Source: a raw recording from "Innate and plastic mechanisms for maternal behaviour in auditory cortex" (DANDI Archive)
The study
Mouse pups away from the nest emit ultrasonic distress calls, and virgin females can learn to retrieve them while co-housed with a mother and litter. The authors image calcium in excitatory or inhibitory neurons of female auditory cortex while playing tones, pup calls and altered calls. The collection was made to ask how much sensitivity to pup calls is innate and how experience and oxytocin shape it.

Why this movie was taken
It is one of many recordings, not chosen for what it shows, so it may be uneventful. Mouse NV41 (C57BL/6), a virgin female co-housed with a mother and litter, was imaged in vivo 24 h after first retrieving pups. Pitch-shifted versions of a pup call were played (the session label reads 61f, pitch 6st, 3st, 9st; 'st' probably means semitones); sound times are not stored. One grey two-photon panel shows a calcium indicator (type not recorded) in inhibitory neurons; cells brighten as calcium rises with firing. Clip 0 to 58.11 s, 228 frames, about 0.26 s apart, from raw frames 228-461 of 980. A 7-frame (1.8 s) running mean blurs fast changes; 1.3 px smoothing; fixed contrast, gamma 0.85. Residual flickering grain is photon noise. No motion or bleaching correction; scale unknown; possibly rotated or mirrored.

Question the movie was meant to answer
Do any inhibitory neurons change in brightness during this playback period, and if so, which ones, when and for how long?

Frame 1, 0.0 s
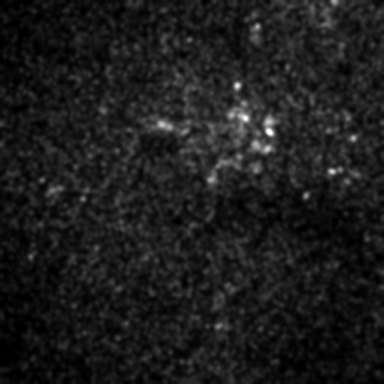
The labelled cells are inhibitory interneurons in the auditory cortex of a virgin female mouse that began retrieving pups a day earlier. These GABA-releasing neurons are driven by thalamic and local excitatory input, and they limit how strongly and how long nearby excitatory cells answer a sound. Spikes open voltage-gated calcium channels, so the indicator brightens quickly and then fades over roughly a second or so as calcium is cleared. Playing a pup call at shifted pitches asks how far inhibition tolerates departures from the natural call; other work links retrieval experience and oxytocin to changes in the balance of excitation and inhibition here.

At this moment most of the tissue is dim, consistent with sparse labelling and low resting calcium. The strongest signal comes from a cluster of compact spots beside a thin, bent, beaded strand, which is probably a dendrite or axon of a labelled interneuron. Many spots may be pieces of neurite crossing the focal plane, and a few larger, softer patches could be somata. A darker patch near the elongated bright element may be a vessel or unlabelled cell bodies. One frame cannot separate active cells from those that simply hold more indicator, so this serves as the baseline.

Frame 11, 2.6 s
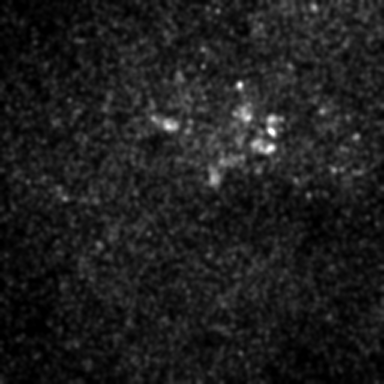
The interneurons' fine processes are probably just beginning to respond, while tissue moving slightly through the focal plane explains most of what changes before that. Signal across the field, even well away from the bright cluster, is flat until about 2.3 s and is up roughly 4% by 2.6 s, as calcium entering many thin labelled processes would make it. The movement comes earlier: the bright cluster and the separate elongated element shift together by a small, similar amount, the bent neurite loses its crisp outline from about 1.3 s while its far end becomes a rounder blob, and the dark patch beside the elongated element fills in. A calcium rise would brighten a process without redrawing it.

The best single candidate is the pair of spots at the lower edge of the cluster, which brighten and join into a curved shape by 2.6 s. This could be calcium entering one cell or neurite as the wider rise starts, but a new slice through the same structure explains it nearly as well. A rise and decay at fixed shape would favour firing.

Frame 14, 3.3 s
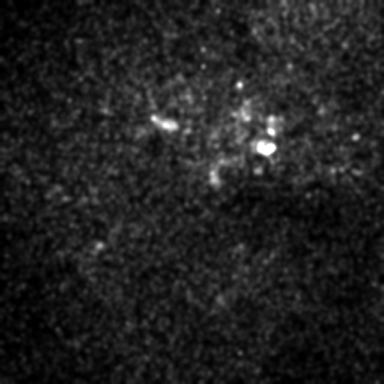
Many labelled processes now probably take up calcium together, and one interneuron, or a stout piece of one, responds most strongly. Tissue signal away from the cluster climbs from about 4% to 12% above its resting level between 2.6 and 3.3 s, and by nearly 20% in the half of the field that holds the cluster. The brightest-labelled tissue gains most in proportion, which points to indicator in neurites rather than stray light. In mouse visual cortex such neuropil signals reflect the summed activity of many processes and answer stimuli more reliably than nearby somata [PMC5519560].

The curved structure at the lower edge of the cluster brightens at every step and by 3.3 s is a compact, heart-shaped body at the display's ceiling, while the two spots just above hold roughly steady. The notched curve filling in could be a soma whose indicator-poor nucleus is swamped by bright cytoplasm, though that is a guess. The elongated element also brightens and its side arm more than doubles, so it may belong to a second active cell.

Focus still shifts, since the bent neurite regains its thin outline. The 1.8 s averaging turns an abrupt onset into a ramp, and without sound times a call response cannot be claimed.

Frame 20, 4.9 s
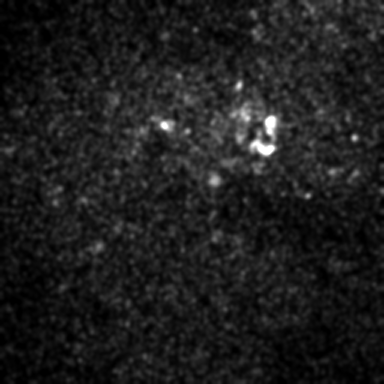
The shared response peaks and is already ending, while the lower interneuron stays bright longer. Signal in the surrounding tissue reaches about 14% above rest near 3.8 s and has fallen to about 2% by 4.9 s. A rise and fall of fine processes over the whole field is hard to get from re-slicing one cell, so it supports the firing I read at 3.3 s. The lower body still touches the display's ceiling, which hides its peak, but it has begun to shrink: from about 4.4 s its notch reopens and it becomes an arc with an arm reaching away from the upper spots.

The upper of the two spots above it rises about a second after the lower body, from about 3.6 s, and saturates by 4.9 s, merging with its partner, which changes little. This could be a second neuron or neurite with a later burst. Focus may add to it, because the bent neurite again loses its outline to a round blob. The elongated element shrinks to one spot, through focus or falling calcium. A faint link now runs from the pair toward the arc around a dark centre, so they may belong to one interneuron, perhaps cytoplasm around a nucleus or a looping neurite.

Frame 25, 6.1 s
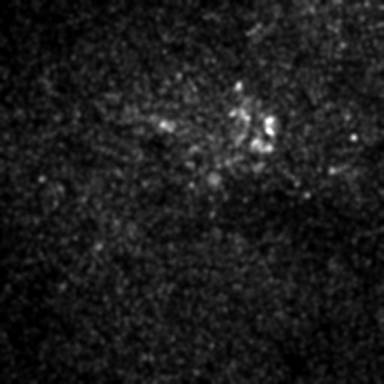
The lower interneuron loses most of its brightness in about a second, probably as calcium is cleared after firing. From 5.1 s it drops off the display's ceiling step by step, its lower belly fading most, until two modest lobes joined by a weak bridge remain. The fall is shared: the tissue signal is back to rest by about 5.1 s and dips some 3% below it near 6 s, and the elongated element fades too. The body therefore lags the fine processes slightly, which fits a cell with a larger calcium load to clear, though display saturation may exaggerate the delay. The undershoot could be a brief lull in background firing, a blood-volume change or a small shift in depth.

The upper spot of the pair dims later than the body and separates again from its partner.

Focus is also changing. The bent neurite's far end dims but stays round, while a different thin, curved strand appears in the beaded patch below the topmost spot. Uneven fading within the body may partly come from this, but a rise and fall of roughly 3 s shared with the whole field makes firing the better explanation.

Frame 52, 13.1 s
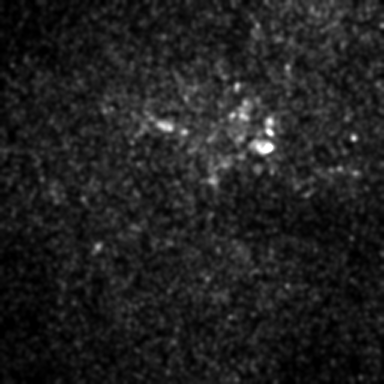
The lower interneuron probably fires a second time, again together with the fine processes around it. Its two lobes stay modest until about 10 s. The lobe farther from the pair brightens from about 10.5 s and eases by 12.3 s while the tissue signal stays flat, so that early change is local and may be refocusing. The larger rise comes after 12.5 s: by 13.1 s the body is a notched shape at the display's ceiling, and the surrounding tissue is up about 8% and still climbing. The two spots just above do not yet share this gain, and the upper one is dimmer than at 6.1 s.

Focus still shifts: the topmost spot weakens around 8.4 s and recovers only partly, and the bent neurite breaks into faint beads. The body nevertheless brightens in step with tissue far from it, as it did in the first episode, which favours renewed calcium entry over one returning focal slice.

Two shared rises roughly 10 s apart could reflect repeated sounds, spontaneous bursts or repeated arousal; without sound times these cannot be separated.

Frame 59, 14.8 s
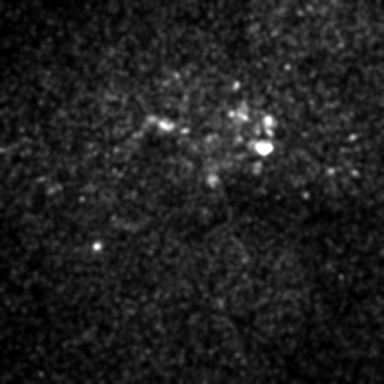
The second shared response reaches its peak, with more structures taking part than the lower interneuron alone. Tissue signal climbs to about 15% above rest near 14.1 s, slightly more than in the first response, and is down to about 7% by 14.8 s. The lower body's notch fills by about 13.6 s and the body stays at the display's ceiling, so whether its calcium is still rising or has begun to fall cannot be seen.

The elongated element brightens again and its side arm roughly doubles, repeating what it did in the first response; it is a second candidate for an active cell. A small, isolated spot far from the cluster also changes, from a faint streak to a bright point nearly twice as strong. That could be a bouton or thin neurite filling with calcium, since it peaks with the surrounding tissue, or one coming into focus.

Focus does change: the lower spot of the pair dims while the upper one enlarges, and the distant round spot weakens slightly. The upper spot's gain follows the lower body's by about half a second, so it could be a later burst or part of the same shift.

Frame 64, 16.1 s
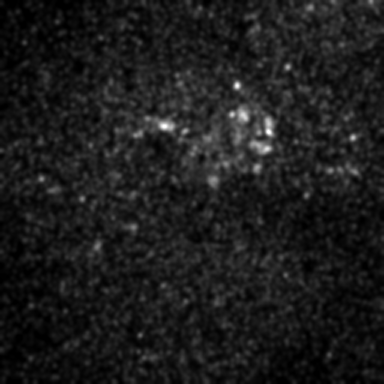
The second response ends across the tissue, so calcium clearance probably accounts for much of the lower interneuron's fall. Tissue signal drops from about 7% above rest at 14.8 s to rest by about 15.6 s, and the lower body leaves the display's ceiling over the same time and then changes little, leaving two lobes and a bridge much as at 6.1 s. The elongated element dims with them. At half height the body was bright for about 2 s, as in the first episode, and the 1.8 s averaging means the true burst may be shorter.

Focus moves as well. The topmost spot sharpens while everything else dims, the two spots above the body swap dominance, and thin neurites in the darker tissue vanish. The distant isolated spot fades from a point back to a faint streak, which either falling calcium or focus could produce.

Movement may therefore have steepened the body's decline, but a decline shared with fine processes over the whole field is better explained by a population response ending.

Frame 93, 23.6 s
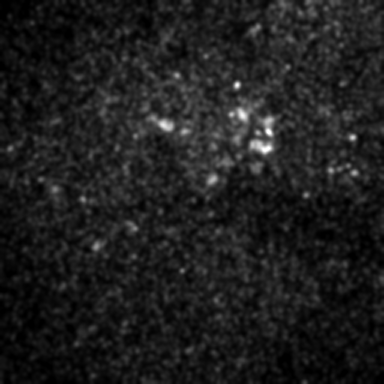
The lower interneuron probably starts a third bout, weaker than the first two, after a quiet stretch of several seconds. Its body fades further until about 20-21 s and by 23.6 s is clearly brighter, with only a small part at the display's ceiling. The surrounding tissue again rises with it, but only by about 4-5%, a third of the earlier responses, and mostly in the half of the field that holds the cluster. A smaller shared signal beside a smaller rise in the body suggests weaker drive rather than a worse slice. The body keeps nearly the same two-lobed, notched outline as at 16.1 s, which also favours calcium rising within one structure.

Focus has not been still: the topmost spot stretches around 20-21 s and then rounds up, and the elongated element regains definition late on. Refocusing may therefore contribute.

Shared rises now recur near 3, 13 and 23 s. Regular playback could pace them, with a smaller response if this version of the call drove the cells less or if they had adapted, but spontaneous bursts or periodic arousal remain possible without sound times.

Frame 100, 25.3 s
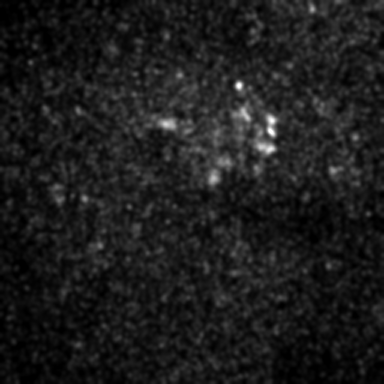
The third shared response ends here, although the lower interneuron only partly dims. Tissue signal peaks about 5% above rest near 24.3 s and is back to rest by 25.3 s, which supports a short, weak population response. The body stays near the display's ceiling until about 24.8 s, then dims modestly as its far lobe shrinks and its notch blurs. Its decline alone is poor evidence for calcium clearance, because the tissue is sliding again: the whole cluster shifts slightly sideways, the beaded patch below the topmost spot thins to a narrow strand, the elongated element dims, and small distant spots fade.

The upper of the two spots above the body does the opposite. It brightens mostly between 24.1 and 24.6 s, reaches the ceiling, and links with the spot below. It again follows the lower body by half a second or more, as a later-firing cell or neurite would. However, a small spot beside the pair fades away at the same time, so a new slice through the same processes explains it at least as well.

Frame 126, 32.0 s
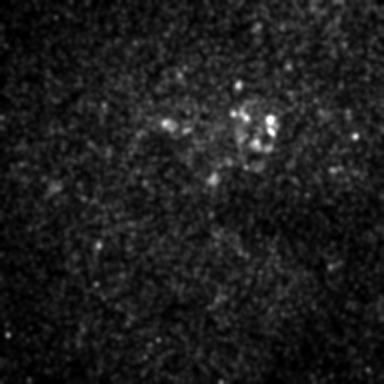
The interneuron population is quiet through this interval, and the lower interneuron's lingering brightness ends. Signal in the surrounding tissue stays within about 2% of rest. The lower body nevertheless brightens slightly again, with one lobe near the display's ceiling at 26.4 s, before dropping by 27.6 s. With no shared rise, this tail is either the cell's own extra spikes or a passing slice, and the cluster's small sideways shift at the time favours the slice. The body breaks up as it dims, and a small spot beside the upper pair reappears, making a ring-like arrangement by 28.7 s. From 29.7 s two lobes recover modestly, but the lobe farther from the pair now dominates and a gap opens between them by 32.0 s. That redrawing without any tissue-wide rise fits a new slice better than a fourth burst.

The upper spot of the pair brightens from about 31.0 s into a rounded, saturated body by 32.0 s, while its lower partner barely changes. A burst confined to that cell is possible. However, a separate bead appears in the patch below the topmost spot over the same second, so refocusing remains at least as likely.

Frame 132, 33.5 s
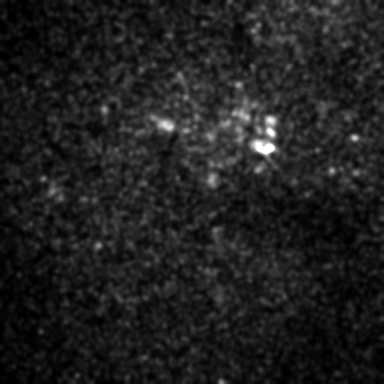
The lower interneuron probably fires a fourth time, and the fine processes around it respond with it. Its two separated lobes barely change until about 32.5 s; then the lobe nearer the upper pair gains most, both reach the display's ceiling by 33.3 s, and they fuse into the notched body seen in earlier bouts. Tissue signal starts to rise at about 33.0 s and is 8% above rest and climbing at 33.5 s. A thin, straight process now extends from the body away from the pair, probably a dendrite or axon of this cell revealed by incoming calcium or better focus. The elongated element grows a tail, as its side arm did in the first two responses.

Shared rises near 3, 13, 23 and now 33 s make a roughly 10 s rhythm hard to dismiss as chance. Regularly spaced sounds are a good candidate, but without stimulus times that remains a guess.

Focus also changes: the topmost spot and the beaded patch below it fade. Sounds can trigger brief whisker and body twitches in mice, and such movements are themselves represented in auditory cortex [PMC13326863], so an arousal response or a shared displacement could follow the same rhythm.

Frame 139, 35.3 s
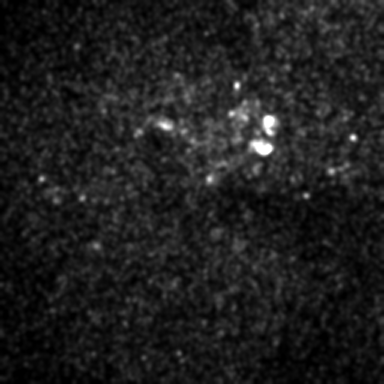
The fourth response passes its peak across the tissue while the lower interneuron still holds raised calcium. Tissue signal reaches about 14% above rest near 34.3 s, as large as the first response, and falls to about 5% by 35.3 s. The lower body's notch fills by 34.3 s, then partly reopens by 35.3 s while the body stays at the display's ceiling, so its own decay is hidden but appears to lag the fine processes, as in the first episode.

The tissue also shifts in depth, mainly between 34.3 and 34.8 s: the topmost spot sharpens into a point, a dark patch deepens beside the elongated element, and a faint strand appears between the body and the bent neurite's far end. The straight process fades while its body stays bright, so focus probably helped reveal it at 33.5 s.

The pair's upper spot swells to the ceiling from about 34.3 s and joins its lower partner. It was similarly rounded at 32.0 s, when the lower body was dim and the tissue quiet. If those planes match, calcium explains the lower body's difference better than slicing does. The upper spot's own late rise coincides with the depth shift and remains ambiguous.

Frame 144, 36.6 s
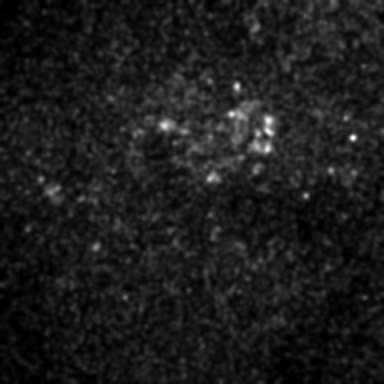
The fourth response ends, and calcium clearance is the likeliest reason for the lower interneuron's fall. Tissue signal is back to rest by about 35.8 s. The body begins to leave the display's ceiling at about the same time and dims stepwise until two modest lobes remain at 36.6 s, the lobe farther from the upper pair fainter. Counting from 32.5 s, the episode lasts roughly 3 to 4 s at its base, and about 2.5 s at half height, much like the first.

The pair's upper spot dims later, mostly after 36.1 s, while its lower partner stays fairly bright and separates from it. Staggered declines could mean calcium clearing from two active structures, the upper one later in both its rise and its fall. The elongated element dims and loses its side arm, which also fits falling calcium, since that arm brightened in earlier shared responses.

A change of depth accompanies this: a small spot beside the pair brightens, recreating the ring-like arrangement of 28.7 s. Focus may therefore contribute to the shapes, but it does not explain why fine processes across the field brightened and dimmed together.

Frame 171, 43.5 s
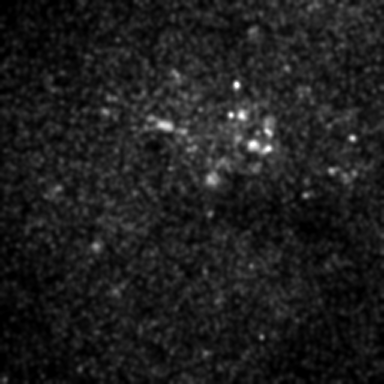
The lower interneuron probably begins a fifth bout, close to when the roughly 10 s rhythm predicts one. After its fourth episode the body stays modest for about 6 s, briefly forming a thin arc near 38.9 s and dimming to a soft patch by 41.2 s. Most of its gain comes after 42.5 s, and by 43.5 s both lobes are bright, the one farther from the upper pair the most. A gap still separates them, as it did just before they fused in the fourth bout. The surrounding tissue, quiet since about 36 s, begins to rise at about 43.0 s and is 4% above rest at 43.5 s, so the timing is again shared.

The pair's upper spot does the opposite. It is bright until about 39.9 s, then fades over some 3.5 s to a broad, faint patch, while its lower partner persists. Calcium clearance is possible, but the broadening suggests it is leaving focus. The beaded patch below the topmost spot meanwhile condenses into two compact spots, so refocusing may also boost the lower lobes. The shared timing favours a paced neural response, with sound or arousal the possible pacemaker.

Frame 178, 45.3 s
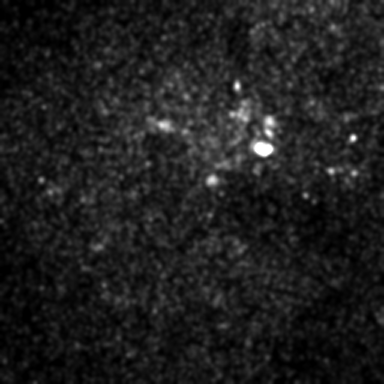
The lower interneuron fires its fifth bout, and this is the clearest case for calcium rather than movement. Its two lobes join by 43.8 s, mainly as the lobe nearer the upper pair brightens. The notch fills by 44.5 s, and the body stays at the display's ceiling through 45.3 s, hiding any further rise or decay. Compared with 42.5 s, when the surrounding landmarks make almost the same pattern, the body at 44.8 s is at least twice as bright. Tissue signal peaks about 8% above rest near 44.5 s and is down to about 4% by 45.3 s. That is roughly half the fourth response, so the wider population answered less even though this body saturated again.

The pair's upper spot brightens only from about 44.5 s, condensing from a broad patch while its partner changes little. It also followed the lower body in the first and third episodes by up to a second, but was already bright before the fourth. This could be a second neuron or neurite activated later, or a repeated small change of depth; the beaded patch below the topmost spot loosens over the same second, so the order does not settle which.

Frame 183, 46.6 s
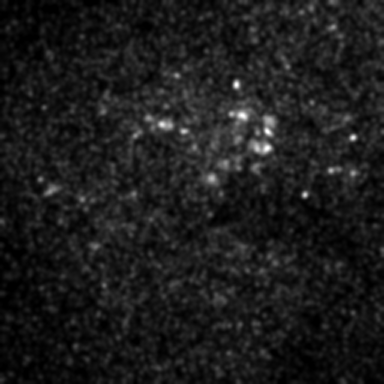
The lower interneuron's fifth bright episode ends, probably as calcium is cleared after firing, about 3 to 4 s after it began. The tissue signal leads the way, reaching rest by about 45.7 s, while the body is still at the display's ceiling at 45.6 s. Its notch then reopens from 45.8 s and it dims stepwise to two lobes by 46.6 s, the one nearer the upper pair brighter. The pair's upper spot fades later, mostly after 46.1 s, while its lower partner stays fairly bright. This order, fine processes first, then the lower body, then the upper spot, repeats that of the fourth episode.

The tissue also moves through focus: the beaded patch below the topmost spot condenses into one compact spot, and fine branches beside the elongated element come into view. The small spot beside the pair sharpens, remaking the ring-like arrangement seen at 36.6 s. The ending therefore repeats in shape as well as brightness. A movement locked to each response could redraw the spots, but it would not readily make tissue across the field fall back to rest first.

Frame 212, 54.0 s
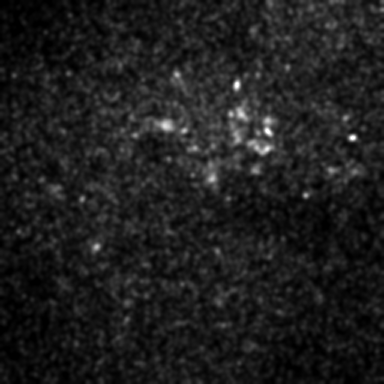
The interneuron population responds again on schedule, but weakly, and the lower interneuron barely joins in. Tissue signal leaves rest at about 53 s and is 5% above it by 54.0 s, about 8% in the half of the field that holds the cluster, roughly 10 s after the fifth response and about as large as the third. The rhythm therefore continues. The lower body's arc fades to a soft patch by about 49-50 s and regains modest brightness from about 50.5 s, before the shared rise, so that early recovery is probably refocusing. By 54.0 s it is a thin V with an arm reaching away from the pair, with only one lobe bright. Weaker drive, adaptation, or a slice that misses the cell's brightest part could each explain this.

The pair's lower spot stays the brighter of the two, while the upper one merely condenses from a broad patch. Focus is drifting too: the beaded patch below the topmost spot loosens into a branched shape with a strand below it, and the bent neurite grows faint.

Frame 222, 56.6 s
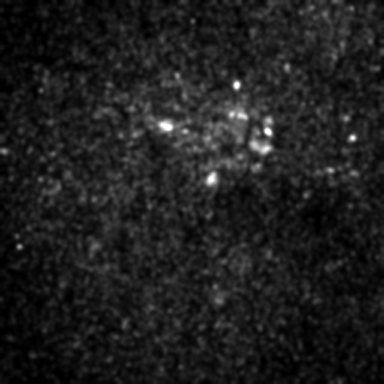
The sixth response stays weak in the lower interneuron, but a second shared rise follows about 2 s later with a different distribution. The body's thin V thickens slightly by 54.5-54.8 s, then settles into two lobes with a bridge, never regaining the broad, saturated form of the strong bouts. Tissue signal holds about 4-6% above rest, eases near 56.1 s, then rises to about 7% by 56.6 s. This time the tissue on the far side of the cluster from the topmost spot gains as much as the rest, whereas earlier responses were strongest around the cluster.

At the same moment, mostly between 56.1 and 56.6 s, the elongated element brightens by nearly half to the display's ceiling, and the soft patch at the bent neurite's far end becomes the brightest it has been. Their timing with the wider rise makes calcium entry a good explanation, perhaps a different subset of interneurons firing. Refocusing may contribute, since both also become more compact and the beaded patch below the topmost spot has condensed into two spots. The pair's lower spot stays bright while its upper partner remains modest.

This extra rise falls outside the 10 s rhythm, so not every event follows it.

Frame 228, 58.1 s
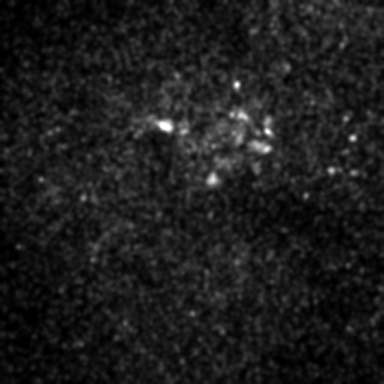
The late shared rise fades, while one structure away from the lower interneuron stays bright. Tissue signal falls from about 7% above rest at 56.6 s to about 1% by 58.1 s, and the soft patch at the bent neurite's far end dims with it and becomes triangular. The elongated element stays near the display's ceiling as faint processes emerge beside it. It may be an interneuron still holding raised calcium, or one that has moved into better focus; no decay is seen before the clip ends. The lower body dims only modestly, its notch fills, and its two lobes flatten into a slanted patch from about 57.3 s, which looks more like a new slice than a bout.

Over the whole clip, the fine processes of the labelled population brightened together about every 10 s: strongly near 4, 14 and 34 s, less near 44.5 s, and weakly near 24 and 54 s. The lower interneuron is the clearest cell in this response, saturating in four of these bouts and rising weakly in the third. Movement redraws many small spots but does not readily explain the shared rises. Pup-call responses cannot be identified without sound times.

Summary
Inhibitory interneurons restrain how strongly and how long nearby auditory cortical cells answer sound. When they fire, calcium enters and the indicator brightens, then fades as calcium is cleared. Here the labelled tissue brightened as a population about every 10 s. Away from the bright cluster, the signal from fine processes rose about 14-15% above rest near 4, 14 and 34 s, about 8% near 44.5 s, and about 5% near 24 and 54 s, each time for 2 to 3 s. An extra rise of about 7% came at 56.6 s. One structure at the lower edge of the cluster, probably an interneuron soma or stout neurite, followed these rises most clearly: it saturated in four bouts (about 2.6-6, 12.5-15.6, 33-36.6 and 43-46.6 s) and rose weakly in the third (about 23-27 s). Each probably reflects firing followed by calcium clearance. The elongated element and its side arm joined the strongest shared responses. The tissue also kept moving slightly through focus, redrawing thin neurites and making small spots appear and vanish.

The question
The movie answers this largely, but not for sound. Inhibitory processes across much of the field change in brightness together, and the lower interneuron is the best single cell: modest at 0.0 s, saturated at 13.6 s, dim at 32.0 s, saturated at 44.8 s and modest at 58.1 s. It stays above half height for about 2 to 2.5 s in each strong bout, with onsets about 10 s apart. At 44.8 s it is at least twice as bright as at 42.5 s although the landmarks around it look nearly the same, so focus alone is a poor explanation. The elongated element is the next candidate, near 4, 14 and 34 s and from 56.6 s; the pair's upper spot is weaker evidence. Saturation hides peak size, the running mean blurs onsets, and uncorrected movement keeps small spots uncertain. Without sound times, no change can be assigned to a pup call or its pitch.

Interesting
1. The shared rises recur about every 10.2 s but vary threefold in size. In two other pup-call recordings of this dataset, weaker tissue-wide swings also tend to recur near 10 s, and in two tone recordings near 5 s, which supports pacing by playback. Unequal sizes could then reflect different pitch shifts, adaptation or brain state. I am confident of the rhythm and moderately confident of a playback cause; sound can also evoke arousal and twitches that reach auditory cortex [PMC13326863]. Stimulus times, silent trials and face video would separate these.

2. The rise at 56.6 s falls outside the rhythm, lifts tissue that responded less before, and coincides with jumps in the elongated element and the bent neurite's far end while the lower interneuron hardly changes. It may be a spontaneous event in a different subset of interneurons, or partly refocusing. Confidence is low to moderate. A calcium-insensitive second label would test this.

3. The pair's upper spot rises up to a second after the lower body in most episodes, yet at 32.0 s it is saturated while the lower body is dim and the tissue quiet. They may be separate neurons with different drive, or the order may trace a repeated path through focus. Confidence is low. Faster volumetric imaging with motion correction would test this.

